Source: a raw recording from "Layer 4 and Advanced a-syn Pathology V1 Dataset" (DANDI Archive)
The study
Alpha-synuclein preformed fibrils, which seed Lewy-like aggregates, were injected into mouse primary visual cortex (V1), and neuronal calcium was imaged there in vivo months later, to follow activity in layer 4 and at an advanced stage of pathology.

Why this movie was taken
It is one of many recordings, from the advanced-stage group (Thy1-jRGECO1a mice), a spontaneous activity run 11 months after injection. The file does not say whether this mouse got fibrils or was a control. Two-photon imaging of jRGECO1a, a red calcium indicator in excitatory neurons that brightens when they fire; it does not label aggregates. Left: fluorescence, fixed contrast. Right: same field, rise above each pixel's 30th percentile in this clip (dF/F), black 0%, white +75%; fine speckle is noise, embossed edges are tissue motion. The clip is an excerpt (raw frames 1142-1741 of 3000, 10 Hz), 150 frames over 59.6 s, 4 raw frames averaged per frame, rigidly aligned and smoothed in time and space, so fast events are blurred. Scale not recorded; the picture may be rotated or mirrored. It was not chosen for its content and may be uneventful.

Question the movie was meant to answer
Which cells in this field, if any, change in calcium signal during a spontaneous run, when, and how much in common?

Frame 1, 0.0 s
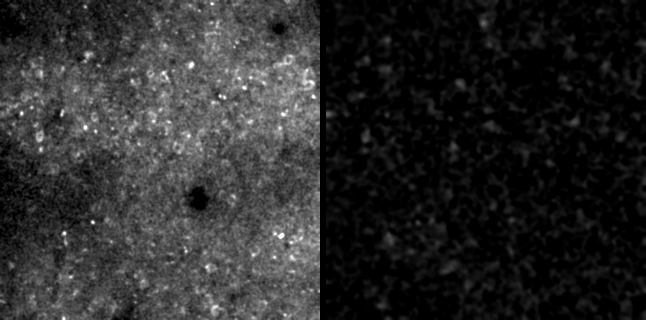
These are excitatory neurons of mouse primary visual cortex, filmed in the living animal. Thy1-driven jRGECO1a fills their cell bodies and the neuropil, the dense mesh of dendrites and axons between them. When a neuron fires, voltage-gated channels admit calcium, which binds the sensor and brightens it; pumps and buffers then clear the calcium. In Thy1-jRGECO1a mice the signal halves in under 0.2 s once visual responses end (PMC6181368), so the averaging here sets the shortest event seen, and a signal lasting longer than about a second probably means continued firing. Many somata appear as small rings because the indicator stays largely in cytoplasm around a dimmer nucleus. The compact bright spots are probably indicator trapped in lysosomes, known for this sensor (PMC4846379), and need not mark active cells or aggregates. The two round dark gaps are probably blood vessels seen end-on, and the broader dim patches may lie under surface vessels or express less sensor.

With no stimulus, recurrent circuits and brain state should drive whatever firing occurs. The run asks whether cells fire singly or together; fibril-seeded pathology could alter that, but this mouse's treatment is unknown.

At this moment the population looks quiet: the dF/F map holds only faint, scattered patches near noise level, with no clearly active soma and no neuropil-wide rise. Bright cells in the fluorescence view therefore reflect resting indicator level, rather than current firing.

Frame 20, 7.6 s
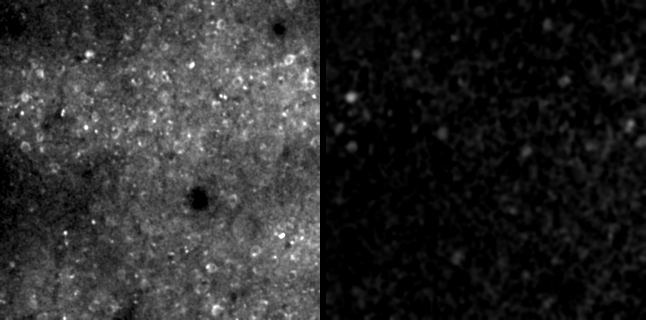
Individual neurons are now firing in brief, scattered episodes, while the surrounding neuropil stays near baseline, so the quiet start was a short lull. A soma beside the large vessel rises strongly at 1.2 s and is back near baseline by 2.4 s. That fits a short burst followed by calcium clearance. A ring-shaped soma near the smaller vessel is bright at 4.0 s, still raised at 5.2 s as two close neighbours join it, then fades, suggesting longer or repeated firing.

Some cells return. One at the far left edge of the field lights up at 4.0 s, drops out, and rises again at 7.6 s, and a weaker neighbour follows the same pattern. Shared input could link these two, but two coincidences could be chance.

Most somata stay flat, and the active set keeps changing. This looks like sparse, mostly unsynchronised spontaneous activity, with small local groupings and no population-wide event. Such sparseness is usual in visual cortex and by itself says nothing about pathology.

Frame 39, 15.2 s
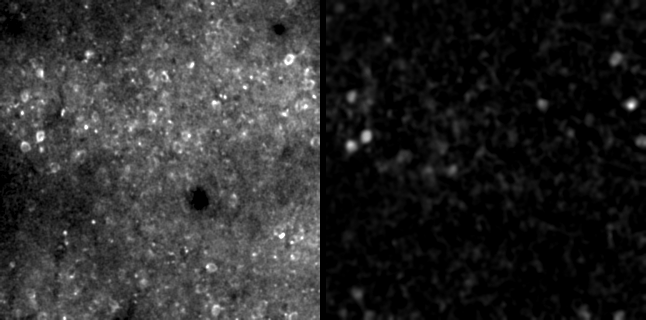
Firing stays sparse, but some of the same neurons keep returning together. The far-left soma outlasts 7.6 s, peaks at 8.0 s and falls silent by about 10 s; it and its weaker neighbour are both raised again at 15.2 s, the neighbour now more strongly. This third coincidence favours shared input or a common brain state over chance, though three events cannot settle it. Cells at the opposite edge are also raised at 7.6 and at 15.2 s, but they are different cells, so they give no evidence of long-range coupling to the pair.

Other neurons follow their own timing. One beside the left pair fires in two bouts, peaking at 12.4 and 15.6 s, and the second overlaps the pair. Another, high in the field, already active briefly at 6.0 s, peaks at 9.6 s, clears by about 11 s and fires again at 13.2 s, which marks it as a repeatedly bursting cell. A pair lights with a faint surrounding haze at 14.0 s and is nearly gone by 15.2 s, perhaps local neuropil input or out-of-focus cells.

Most somata remain flat, with no neuropil-wide rise: several cells overlap at 15.2 s without a population event.

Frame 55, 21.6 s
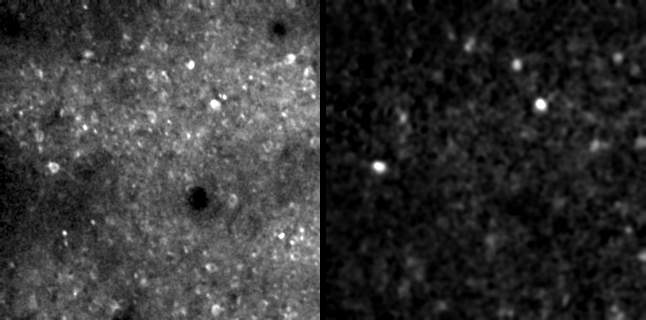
The network makes its first shared rise, a modest one, and firing then passes to a largely different set of neurons. Between 16.4 and 17.2 s the neuropil lifts, reaching about 7% at 16.8 s and most on the side nearest the smaller vessel, while several somata rise with it; a weaker lift returns near 18.4 s. The focal plane barely changes, so this favours shared synaptic input over tissue movement. The left pair, near baseline at 16.4 s, is only weakly raised in these lifts, then silent.

A neuron near the smaller vessel is strongly raised at 16.4 and 17.2 s and gone by 18.4 s, as expected for a short burst and calcium clearance. A cluster far below it rises at 16.8 s, with one cell still raised at 18.4 s. A soma beyond the large vessel peaks at 18.0 s and shows a faint tail at 18.4 s, possibly a dendrite in the focal plane.

Activity thins at 19.6 s. Just below the left pair, a neuron climbs from weak at 19.6 and 20.4 s to strong at 21.6 s, suggesting accumulating or accelerating spikes. The brightest neuron, weakly raised at 15.2 s and then silent, rises abruptly from 21.2 s. Their different onsets argue against a single common trigger. Somata and compact spots blur at 20.8 and 21.2 s, so the tissue has shifted and may exaggerate some of these late rises.

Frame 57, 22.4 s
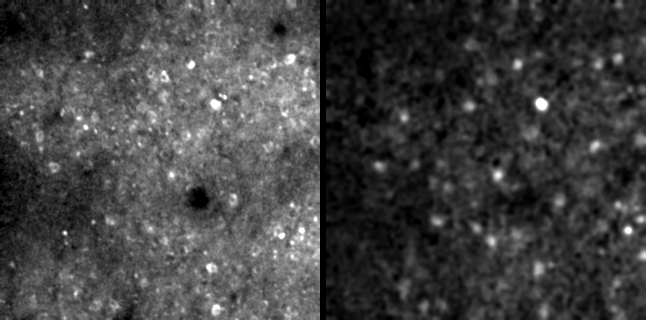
The network now shows a broad, near-synchronous rise, about twice as large as the lift at 16.8 s: within 0.8 s many weakly active neurons join a few strong ones, and the neuropil climbs from about 7% to 14%, most clearly around and beyond the large vessel. A right-edge cluster and a soma beneath the vessel brighten by 22.0 s; the ring-shaped soma beside the vessel and another farther below are clearer at 22.4 s. Their modest signals suggest few spikes per cell, probably from shared synaptic drive or a shift in arousal.

Not every neuron follows. The cell below the left pair falls by nearly half as its firing wanes, while the brightest one stays high, so its firing probably continues.

Some of this rise may not be spiking. Several risers are compact spots, and one has a dark partner beside it, so displacement of the tissue contributes to individual signals. The plane had already shifted at 20.8 to 21.2 s, when the neuropil was lifted by less than 5%, so that earlier shift alone did not produce the lift. Movement of the animal could cause both arousal and such a shift, but it was not recorded here.

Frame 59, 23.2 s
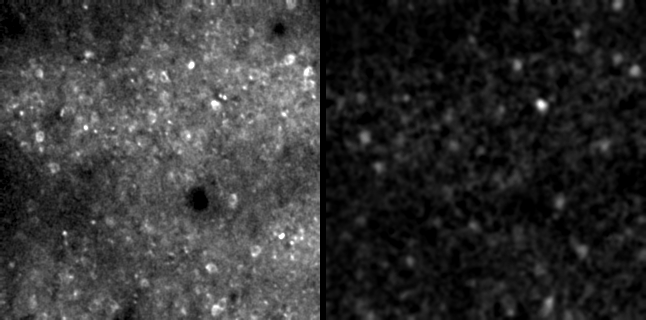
The broad rise falls by more than half within 0.8 s, leaving only a few neurons active. The neuropil drops from about 14% to 6% by 23.2 s, and the right-edge cluster is already weaker at 22.8 s and near baseline at 23.2 s, so no sustained network state appears to follow.

Some of the cell signals in that rise look like displacement rather than firing. The compact spot next to the large vessel and its dark partner fade together, while several rings become clearer, including one at the left and others near the right edge. Such an exchange suggests a small axial shift through the tissue. It does not explain away the neuropil lift, because the plane at 22.8 s still closely resembles that at 22.4 s while the lift has already dropped by nearly a third. Falling synaptic drive with fast calcium clearance is therefore a plausible cause of the decline.

Other signals look more cellular. The ring-shaped soma beside the large vessel peaks at 22.8 s, after the cluster, then fades, fitting its own brief firing. The brightest neuron declines only slowly and remains clearly raised; because calcium clears faster than this, it is probably still firing at a falling rate. A new soma in the lower right becomes weakly raised at 23.2 s, but refocusing could explain it.

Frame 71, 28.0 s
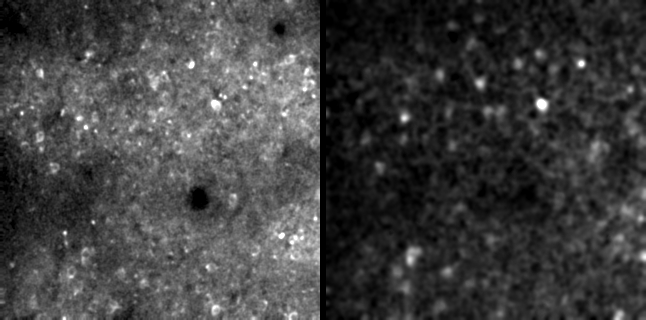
Between two broad rises the population returns to sparse, sequential firing. A soma at the lower edge is bright at 24.0 s and fades over about 1.5 s, slower than calcium clearance alone, so its firing probably tapers off. The left-side ring fires strongly at 25.6 and 26.4 s, joined at 26.4 s by an adjacent cell, while a soma beside the large vessel also peaks. All three are near baseline by 27.2 s, when a neuron near the right edge flares. The brightest neuron fades smoothly and clears by 25.6 s, after the plane has settled back, so that decline reflects its own calcium rather than loss of focus.

At 28.0 s a second broad rise appears within 0.8 s, with the neuropil up about 13%, strongest toward the right edge, and many scattered cells and compact spots. Increased arousal or shared synaptic drive could do this, but different rings are now sharp, including a lower-left cluster, while some right-side rings fade, so axial tissue movement again probably contributes. The brightest neuron returns with it, already strong at 27.6 s when the neuropil is only half as high. That early start favours real firing, perhaps recruited or amplified by the same drive, although some refocusing remains possible.

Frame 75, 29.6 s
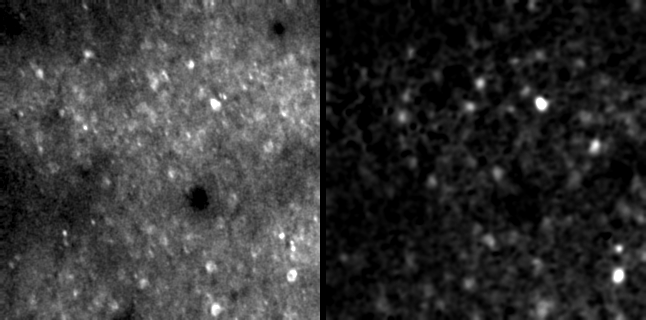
The second broad rise declines gradually while a changing set of cells stands out from it. The neuropil peaks at about 15% at 28.4 s, is still near 10% at 29.2 s and about 7% at 29.6 s, so this event is outlasting the first.

Within that decline, neurons follow different courses. One below and left of the large vessel climbs to a peak at 28.8 s, while the lower-left cluster fades. A ring-shaped soma in the lower right, weak at 28.4 s, is strongly raised by 29.2 s, and another up and right of the large vessel sharpens out of a diffuse patch. These could be firing in turn.

However, many rings and compact spots blur or vanish by 29.6 s, so tissue movement is probably shifting the plane, and the lower-right ring may have moved into focus. The abrupt loss of the cell below the vessel could be either: this sensor can fall by half in under 0.2 s when spiking stops (PMC6181368), so its speed does not rule out clearance. The neuropil is falling as the plane moves farther from rest, so displacement and the broad lift do not simply track each other. The brightest neuron stays high throughout these changes, as sustained firing would.

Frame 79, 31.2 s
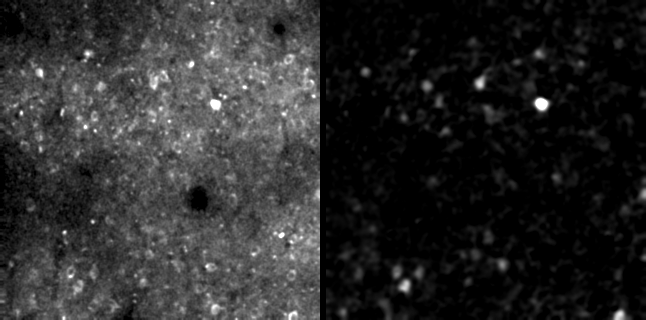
The neuropil sinks back to baseline only now, ending a second broad rise that lasted a little over 3 s, while a few neurons stay active. Somata and compact spots blur at 30.0 s and are crisp by 31.2 s, so the tissue has probably settled back toward a sharper plane. At 30.0 s the plane is farther from rest than at any earlier time, yet the neuropil is lifted only about 5%, so displacement alone does not set the size of the lift. The brightest neuron stays strongly raised through both, which favours sustained firing, with calcium entering about as fast as it is cleared, over refocusing.

The lower-right ring fades from 30.0 to 31.2 s yet remains visible as a dim ring; I suspected it had moved into focus, but this decline now looks more like waning firing and calcium clearance.

A soma in the upper centre, strongly raised since about 28.4 s, dips while the tissue is blurred, is bright again at 30.4 to 30.8 s with a thin tail, possibly a proximal dendrite, then fades sharply. It probably fired throughout. The lower-left cluster returns as focus sharpens, just as it appeared at 28.0 s, so its firing remains uncertain. These staggered courses suggest separate firing rather than one shared event.

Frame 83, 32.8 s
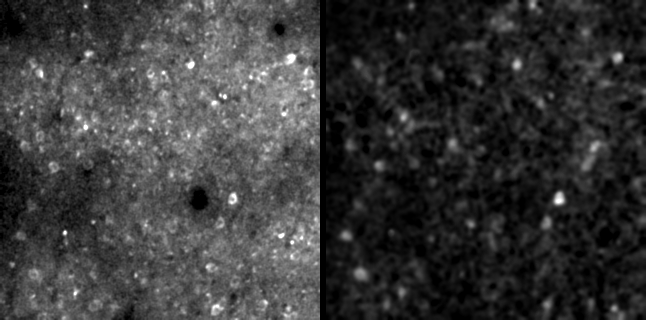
The brightest neuron ends its long active episode, about 5 s in all, just as a third broad rise begins. Its signal is still strong at 32.0 s, falls to about 50% dF/F by 32.4 s and to about a third at 32.8 s, as waning firing and calcium clearance would look. Two compact spots beside it remain sharp, so simple loss of focus is less likely. This neuron was active in both earlier broad rises but falls during this one, so it is not tied to every such event.

After a quiet neuropil at 31.6 and 32.0 s, the mesh lifts by about 9% across much of the field by 32.8 s. The ring-shaped soma beside the large vessel, already faintly in view, climbs steeply from 32.4 s, and a soma near the smaller vessel follows by 32.8 s; both probably fire. Shared drive or arousal could underlie the lift. However, the lower-left cluster fades while other rings emerge nearby, so another axial shift probably contributes.

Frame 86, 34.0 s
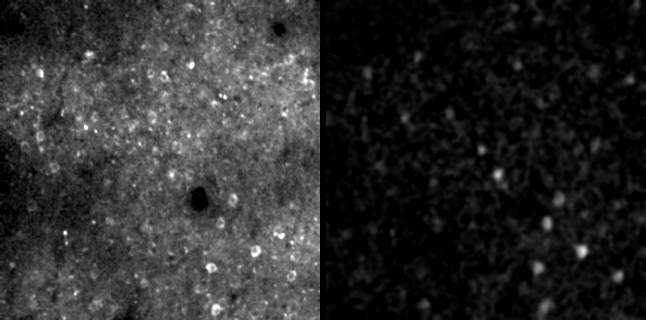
The third broad rise ends within about a second, and activity passes to a few neurons firing one after another, so it leaves no lasting network state. The neuropil is still lifted by about 10% at 33.2 s, sinks by 33.6 s and is near baseline at 34.0 s.

The ring-shaped soma beside the large vessel fades stepwise after 33.2 s, as does the soma near the smaller vessel, both fitting calcium clearance after a short burst. As they fall, a soma up and left of the large vessel rises at 33.2 s and peaks at 33.6 s. Two rings lower down, already in focus at 32.8 s, brighten in place by 33.6 s, which favours firing. Their staggered peaks suggest separate responses, perhaps to a shared rise in excitability.

A lower-left ring roughly halves between 32.8 and 33.2 s and is nearly gone by 33.6 s, which clearance of this fast sensor or a small axial shift could each explain. Two lower-right rings that emerge sharply at 34.0 s could be firing or coming into focus.

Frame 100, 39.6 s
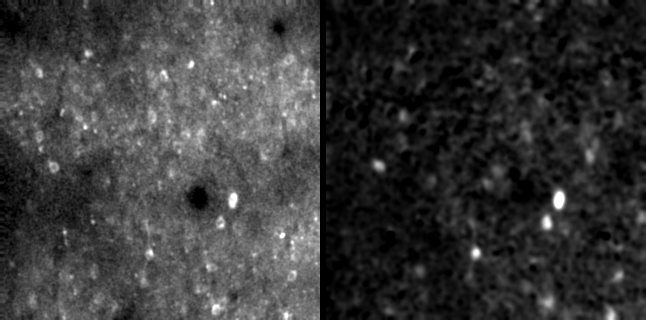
The network makes a second modest shared rise, falls to one of its quietest states, then rises broadly for a fourth time. Near 34.8 s the neuropil lifts by about 5%, as the brighter lower-right ring, an upper-right group and a distant upper-left soma rise together from about 34.4 s. The plane moves only slightly, which favours shared input and firing over refocusing. The ring and the upper-right group stay high to 35.6 s, halve by 36.0 s and are gone by 36.8 s. A soma just above the large vessel is modestly active at 36.0 and 36.8 s, then almost no cell is active by 38.8 s, much as in the lull at 11.2 to 12.0 s.

By 39.6 s the ring-shaped soma beside that vessel has gone from near baseline to the strongest signal in the field. A neighbour below it, a cell farther below with a thin process and one at the left also rise, over neuropil lifted by about 9%. Shared drive or arousal could recruit them, but the tissue blurs from 38.8 s and rings seen at 34.0 s reappear, so the plane has probably shifted again. The vessel-side soma is far brighter than at 34.0 s, which favours real firing there; the weaker risers remain uncertain.

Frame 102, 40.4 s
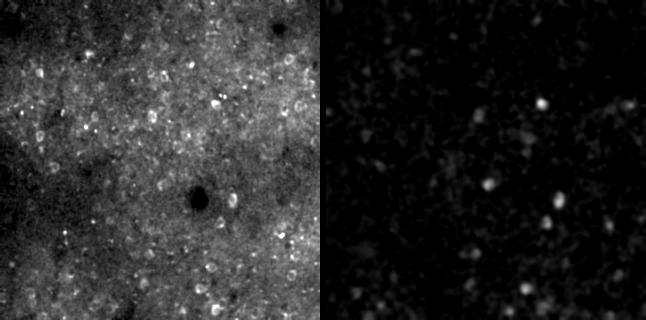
The fourth broad rise ends within 0.8 s, and activity again passes to scattered neurons as the neuropil sinks to baseline. The ring-shaped soma beside the large vessel and its neighbour below stay strongly raised at 40.0 s, then fall together by 40.4 s. Both remain visible as rings, so calcium clearance after firing explains this better than loss of focus. Their shared decline suggests they stopped firing at about the same time, perhaps as common drive waned. The left-side cell and the one with the thin process also fade.

Meanwhile, a soma up and left of the vessel and another near the lower edge strengthen from 40.0 s. What is probably the earlier brightest neuron, beside two compact spots high in the field, rises steadily to become one of the strongest signals. It may be firing again as the vessel-side pair declines, but the spots and many rings sharpen too. The tissue is probably returning to a sharper plane, so these late risers remain uncertain.

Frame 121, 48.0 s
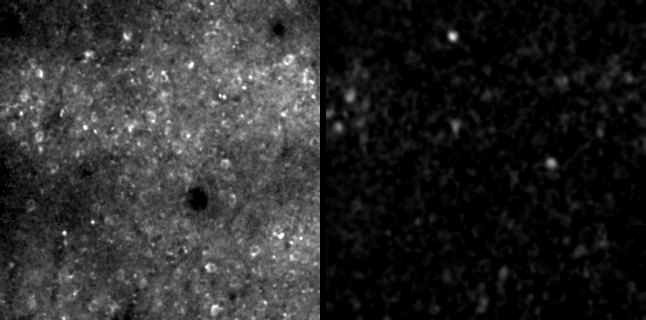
The population returns to sparse, sequential firing with no broad rise at any point between 40.8 and 48.0 s, and the focal plane stays steady, so single-cell signals are easiest to trust here. The neurons active at 40.4 s are almost all near baseline by 41.6 s. The earlier brightest neuron fades while the two compact spots beside it stay sharp, so I now favour a real burst and calcium clearance over refocusing.

A soma just above the large vessel is modestly raised on and off from 42.8 to 46.8 s, suggesting continued or repeated low-rate firing. At the left, an elongated signal, perhaps a soma with a process or two touching cells, grows from 42.8 to a strong peak at 44.0 s and is gone by 45.6 s. A lower ring peaks alone at 46.8 s and fades while staying in view, as after a brief burst.

Two distant somata, one high in the field and one up and right of the large vessel, rise weakly near 44.0 s, lapse, then fire again close in time but not in step: the upper one starts first, the one near the vessel peaks at 47.6 s and is falling by 48.0 s, when the upper one peaks. The upper soma is the repeatedly bursting cell seen early in the run, which has mostly fired without this partner, so chance overlap explains the pairing as well as shared input.

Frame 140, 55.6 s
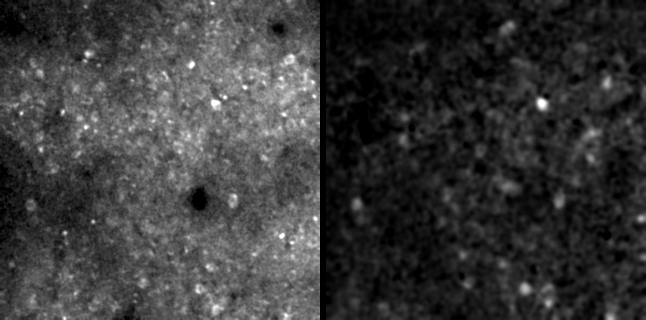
The population thins to a near-silent lull at 52.0 s, fires sparsely, then rises broadly for a fifth time by 55.6 s. The two distant somata are both low again by 49.2 s. The upper one fires strongly again at 53.2 s without the other, alongside the soma just above the large vessel, which fits a cell bursting on its own schedule.

The brightest neuron, beside the two compact spots, is weakly raised at 54.4 s and already near its maximum at 54.8 s, while the plane has hardly moved and the neuropil is still at baseline. It therefore fires before the network-wide rise, perhaps as an early recruit to it or by coincidence, and refocusing cannot easily explain its onset. By 55.6 s the neuropil is lifted by about 10% across much of the field, and the ring beside the large vessel, one at the left and several near the lower edge are modestly raised. However, compact spots and many rings have blurred or dimmed, so axial movement again probably contributes, and the weaker risers remain uncertain.

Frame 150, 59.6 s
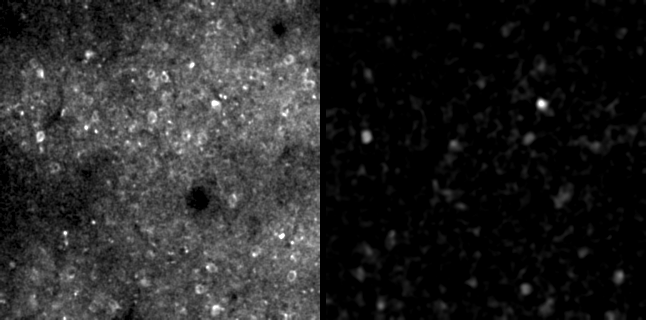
The fifth broad rise is the longest, about 4 s, and comes in two waves: the neuropil reaches about 14% at 56.0 to 56.4 s, sags to about 7% at 57.2 s, climbs again to 13% at 58.0 s and is at baseline by 59.6 s. Shared drive or arousal may sustain it, but the tissue keeps moving, and at 56.4 s it is farther from its resting plane than at any other time. The brightest neuron falls to little above the neuropil at 56.4 s, then returns strongly by 57.2 s. It may have left the plane or paused its firing; sensor kinetics are fast enough for either. Its earlier onset and decline occurred in steadier tissue, so this gap does not undo the evidence that it fires.

The ring beside the large vessel stays visible, peaking at 56.4 s and again weakly at 58.8 s, in step with the two waves, which favours repeated firing. Lower-edge and lower-left somata are strong at 56.4 and 56.8 s, then one up and right of the vessel at 57.6 s and one down and left at 58.4 s, though some may be refocusing.

At 59.6 s the plane is crisp and only the brightest neuron and a left-side ring remain clearly raised. Over the clip, sparse, varied firing is the clearest result. Shared rises also occur, but the large ones coincide with tissue movement; only the small lifts near 16.8 and 34.8 s came with little of it.

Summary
Excitatory neurons in mouse visual cortex carry jRGECO1a, which brightens as spikes admit calcium and dims as pumps and buffers remove it. With no stimulus, recurrent input and brain state probably drive firing. The population began quiet (0.0 s), then fired sparsely: small, changing sets of somata rose for about one to a few seconds while most stayed flat. Near-silent lulls came at about 11.6, 38.8 and 52.0 s.

Five broad rises lifted the neuropil by 9 to 15%, peaking at about 22.4, 28.4, 33.2, 39.6 and 56.0 s, the last in two waves. The first, third and fourth passed in one to three seconds; the second lasted just over 3 s and the fifth about 4 s. None left a lasting network state. The focal plane shifted around each, before the neuropil peak in the first and fourth but most strongly after it in the second. Two smaller lifts, near 16.8 s (about 7%) and 34.8 s (about 5%), came with little plane change. The clearest single-cell signals were repeated strong episodes in the brightest neuron, including 27.6 to 32.4 s, the vessel-side ring's peak at 39.6 s, and an upper soma that burst about ten times.

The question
The movie answers partly. Some neurons clearly change. The brightest neuron is strong at 22.4, 31.2 and 59.6 s but not at 0.0 or 52.0 s; the vessel-side ring and its neighbour are strong at 39.6 s and fall together by 40.4 s; the upper soma fires at 9.6, 13.2, 20.4, 48.0 and 53.2 s, among other times. Most activity is sparse and differently timed.

Little is shared outside the broad rises. Across the whole clip the measured cells correlate well above chance (mean 0.08), but in the frames with a steady plane and quiet neuropil the mean is only about 0.03, against a chance range reaching 0.02. During the large rises about 28% of the measured cells stood out from their surroundings, against about 5% in quiet frames, an upper bound because displacement adds false risers. The lifts near 16.8 and 34.8 s are the better evidence of common drive. Temporal averaging hides fast synchrony. With treatment unknown and no known control, nothing here can be attributed to pathology.

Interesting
1. Broad rises recur with apparent axial movement, and the same link appeared in three other spontaneous runs, one from this mouse and two from others. The animal's own movement could both raise arousal and displace the cortex, or displacement could mimic activity. Displacement alone is not a full account: the neuropil was lifted only about 5% at 21.2 and 30.0 s, when the plane was far from rest, yet about 7% at 16.8 s, when it was close to rest. Axial shifts of several microns accompany behaviour in mouse visual cortex (PMC7318612), and locomotion recruits only a minority of its excitatory neurons in darkness (28% in PMC5030095). Recording locomotion and pupil size, with volumetric imaging and an activity-independent label, would separate the causes.

2. The brightest neuron has little resting signal at 0.0 s yet long, strong episodes, and it was already strong at 54.8 s, before the neuropil rose. It could be a bursting cell with low resting calcium, or an unusually excitable one recruited early. I am fairly confident that it fires; the gap at 56.4 s could be a pause or loss of focus. Targeted electrical recording with simultaneous imaging, then staining for phosphorylated alpha-synuclein, would test this.

3. The vessel-side ring and its neighbour rise together at 39.6 s and, less strongly, near 33.2 s, but the ring also fires without it at 1.2 and 49.6 s. Common input or direct connection could explain the pairing, but both shared events fall inside broad rises, so confidence is low. Event-shuffled correlations over the full recording, then paired recordings or single-cell photostimulation, would test coupling.

